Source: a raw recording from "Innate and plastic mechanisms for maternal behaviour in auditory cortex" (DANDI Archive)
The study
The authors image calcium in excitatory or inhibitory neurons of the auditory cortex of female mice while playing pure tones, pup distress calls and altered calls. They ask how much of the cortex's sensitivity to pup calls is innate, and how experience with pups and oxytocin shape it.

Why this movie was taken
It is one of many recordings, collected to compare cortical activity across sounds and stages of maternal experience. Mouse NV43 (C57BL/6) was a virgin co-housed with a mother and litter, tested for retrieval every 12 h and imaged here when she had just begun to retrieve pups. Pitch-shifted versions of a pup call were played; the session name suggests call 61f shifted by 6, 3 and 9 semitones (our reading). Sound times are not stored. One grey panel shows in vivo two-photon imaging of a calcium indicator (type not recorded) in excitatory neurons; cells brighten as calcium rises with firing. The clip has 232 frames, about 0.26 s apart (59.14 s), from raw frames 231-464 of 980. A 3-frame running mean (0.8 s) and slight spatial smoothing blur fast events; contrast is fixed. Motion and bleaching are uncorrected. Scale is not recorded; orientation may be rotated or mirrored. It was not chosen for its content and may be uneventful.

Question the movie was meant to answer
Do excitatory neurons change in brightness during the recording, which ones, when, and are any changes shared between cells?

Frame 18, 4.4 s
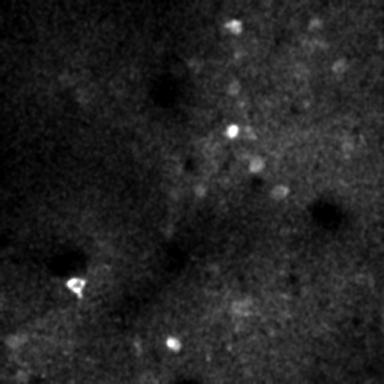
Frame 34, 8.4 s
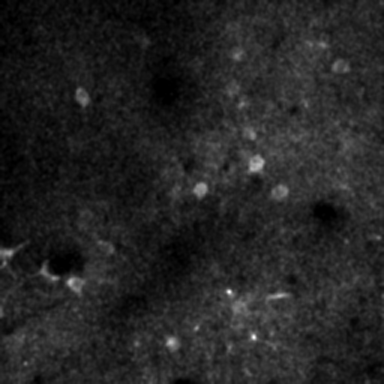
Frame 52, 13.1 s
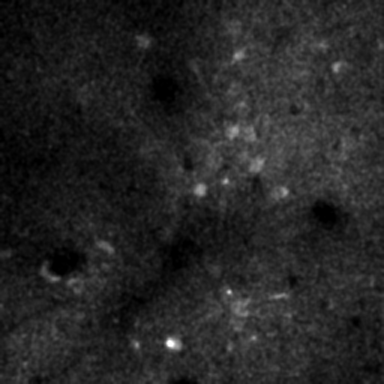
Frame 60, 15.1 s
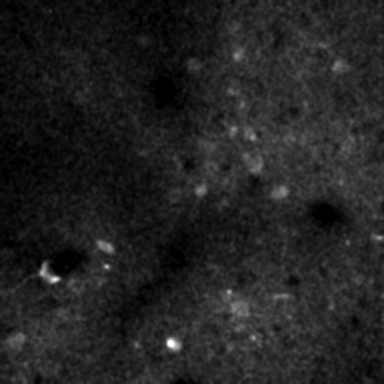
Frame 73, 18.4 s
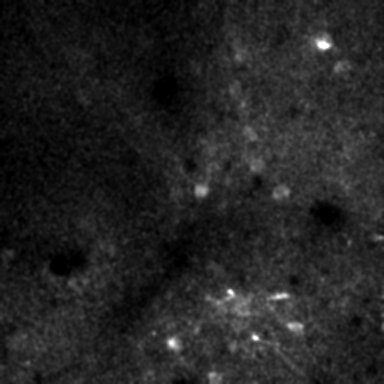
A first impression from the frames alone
The six shared responses may repeat in threes, as if three sounds were cycling. Seen: the notes record six events about 10.2 s apart but do not explain their different sizes. Event 1 (3.3 s) is the strongest. Event 4 (33.8-34 s) is the one noted as recruiting the two upper-edge cells again. Events 2 and 5 (13.3, 44.0 s) look intermediate. Events 3 and 6 (23.6, 54 s) are weak in the cell above the central group. This ordering would fit a three-item sequence with a period near 30.7 s. Inference: the session name, as read in the background, lists three pitch shifts (6, 3, 9 semitones), so one shift could drive the group best. The clip starts at raw frame 231, so the large first response is not simply the first stimulus of the session. There are only two repeats per class and event 4 is weaker than event 1, so adaptation, arousal or chance could also give this pattern.

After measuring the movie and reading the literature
Brain responses to pup calls repeat in threes
In one mouse, cells that respond in time with played pup calls tended to respond strongly, less strongly, then weakly in a repeating cycle of three trials, in both recordings of the same cells, which suggests, without a sound log to prove it, that three sounds were played in a fixed order.

The decisive tests, a stimulus log and all 980 raw frames, are not available, so the cause stays inferred.

The six shared events are responses of a small group of excitatory cells locked to a 40-frame (10.2 s) trial. Two other pitch recordings lock at nearly the same raw-frame phase. The question is whether their unequal sizes repeat in threes.

In the main clip they do, loosely. Of 18 locked ROIs, 17 responded more to events 1 and 4 than to 3 and 6, 15 had events 3 and 6 as their weakest class, and 13 showed the full strong-middle-weak order. The finer claims fail: event 4 is not above event 5, does not specially recruit the upper-edge cells, and the vessel-side cell is not locked. Six events cannot settle it alone. There is no autocorrelation excess at 120 frames, whole-field amplitudes do not follow the cycle (rank 8 of 15), and pattern similarity favours it at wrong phases too.

The useful test is rec_15981043, a second recording of the same cells. Raw frame numbers fix the expected strong, middle and weak trials in advance. The 18 ROIs chosen in the main clip gave 1.27, 0.98, 0.46, 1.59, 0.90 and 0.50, the best of 90 labelings, unchanged by dropping any one ROI, and p 0.008 after detrending. Seventeen of 18 preferred the strong to the weak class and 10 of 18 showed the full order; 62 non-locked ROIs did not (11 of 62, chance). The effect rests on 10 ROIs: the other 8 rank 13 of 90. Both weak trials were the two lowest in only 4 of 18 cells, and the central cell follows poorly. Over both clips period 3 explains 44% of response variance against 20% by shuffle (p about 0.002), 0.007 without event 1.

Adaptation does not predict recovery at every fourth trial, and arousal should not keep phase between recordings. A 0.8 s running mean, fixed contrast and excerpting cannot create a 30.7 s cycle. For this mouse, three sounds played in fixed order is the best explanation (about 80%). That they are the 6, 3 and 9 semitone versions rests on the session name. The difference is mostly shared gain.

Beyond this mouse evidence is thin. NV50 agrees on one measure (contrast rank 2 of 90) but not on pairing (4 of 15); NV115 does not (44 of 90). The tempo movie cannot serve as a control.

This mainly recovers the experimenters' schedule. Graded responses to call pitch are known in marmosets (PMC6367263). The source paper could not be opened, so whether it reports pitch tuning is unknown.

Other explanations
1. Adaptation or bleaching alone, about 4%. For: E1 is largest; responses fall late in rec_15981043. Against: recovery at the fourth trial there; p 0.008 after detrending in that clip alone, p 0.007 without E1.
2. Arousal or cortical state with randomised or single sounds, about 13%. For: variation is largely shared gain (one pattern explains 90% and 79% of responses) and no class pattern remains beyond it (p 0.11). Against: state should not keep the same phase of a 120-frame cycle in a separate recording; chance of that is about 1 in 90 by the labeling test. Not directly testable: no pupil or running data.
3. Motion, display or processing artefact, about 1%. The 3-frame running mean spans 0.8 s and cannot make a 120-frame cycle; contrast is fixed within a clip; the excerpt start only sets which trials are seen; clipping lowers E1. Event-time shifts are sub-pixel.
4. Another number of sounds, about 2%. Periods 2 and 4 give p 0.73-0.97; period 5 p 0.89 raw, 0.03 detrended.
5. Different cell groups for different sounds rather than graded strength: not shown.

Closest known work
Nearest opened: PMC6367263 (passages): marmoset auditory cortex, calls shifted by up to 6 semitones, units tuned to call pitch. Same: pitch-shifted calls, graded responses. Differs: species, spikes, random order. Left as new: only the recovered three-trial order in these files.
- PMC9347310 (passages opened): two-photon imaging of mouse auditory cortex, pseudorandom complex sounds, stability across days. Differs: no pup calls or pitch shifts; order deliberately random.
- PMC4697675 (opened): abstract saying local populations in mouse auditory cortex group sounds into few activity states. Differs: we find mostly shared gain.
- PMC8387235 (passages opened): responses to pup calls in co-housed virgins' left auditory cortex grow up to retrieval onset. Differs: tetrodes and photometry, no pitch comparison.
- PMC4644228 (transformed vocalisations, seen in a reference list): not openable.

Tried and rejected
- Whole-frame and tile autocorrelation: no lag-120 excess.
- Scalar whole-field response: three-cycle pairing ranks 8 of 15 in main, 8 in rec_15981043, 15 in NV50; the field mean is dominated by unlocked firing.
- Population-vector similarity: rank 1 of 15 in main and 1-2 in rec_15981043, but wrong phases in main also give rank 1, so not used as proof. NV50: median rank 4.5-6 near its event phase.
- Cross-session pattern similarity: same-class 0.268 against 0.233, p 0.047, weak.
- Class pattern beyond shared gain: p 0.11.
- Single-ROI tests over both clips: of the 10 ROIs tested, 4 had p below 0.05 ((314,22), (266,123), (245,95), (289,55)) and 6 did not.
- NV50: pairing rank 4-5 of 15. NV115: pairing rank 6 of 15 with 7 locked ROIs, 1 of 15 with 31 looser ROIs; contrast 44 of 90.
- Tempo movie: 1 locked ROI of 270, pairing rank 12-14 of 15; says little.
- Full 980-frame test and stimulus-log alignment: cannot be run.

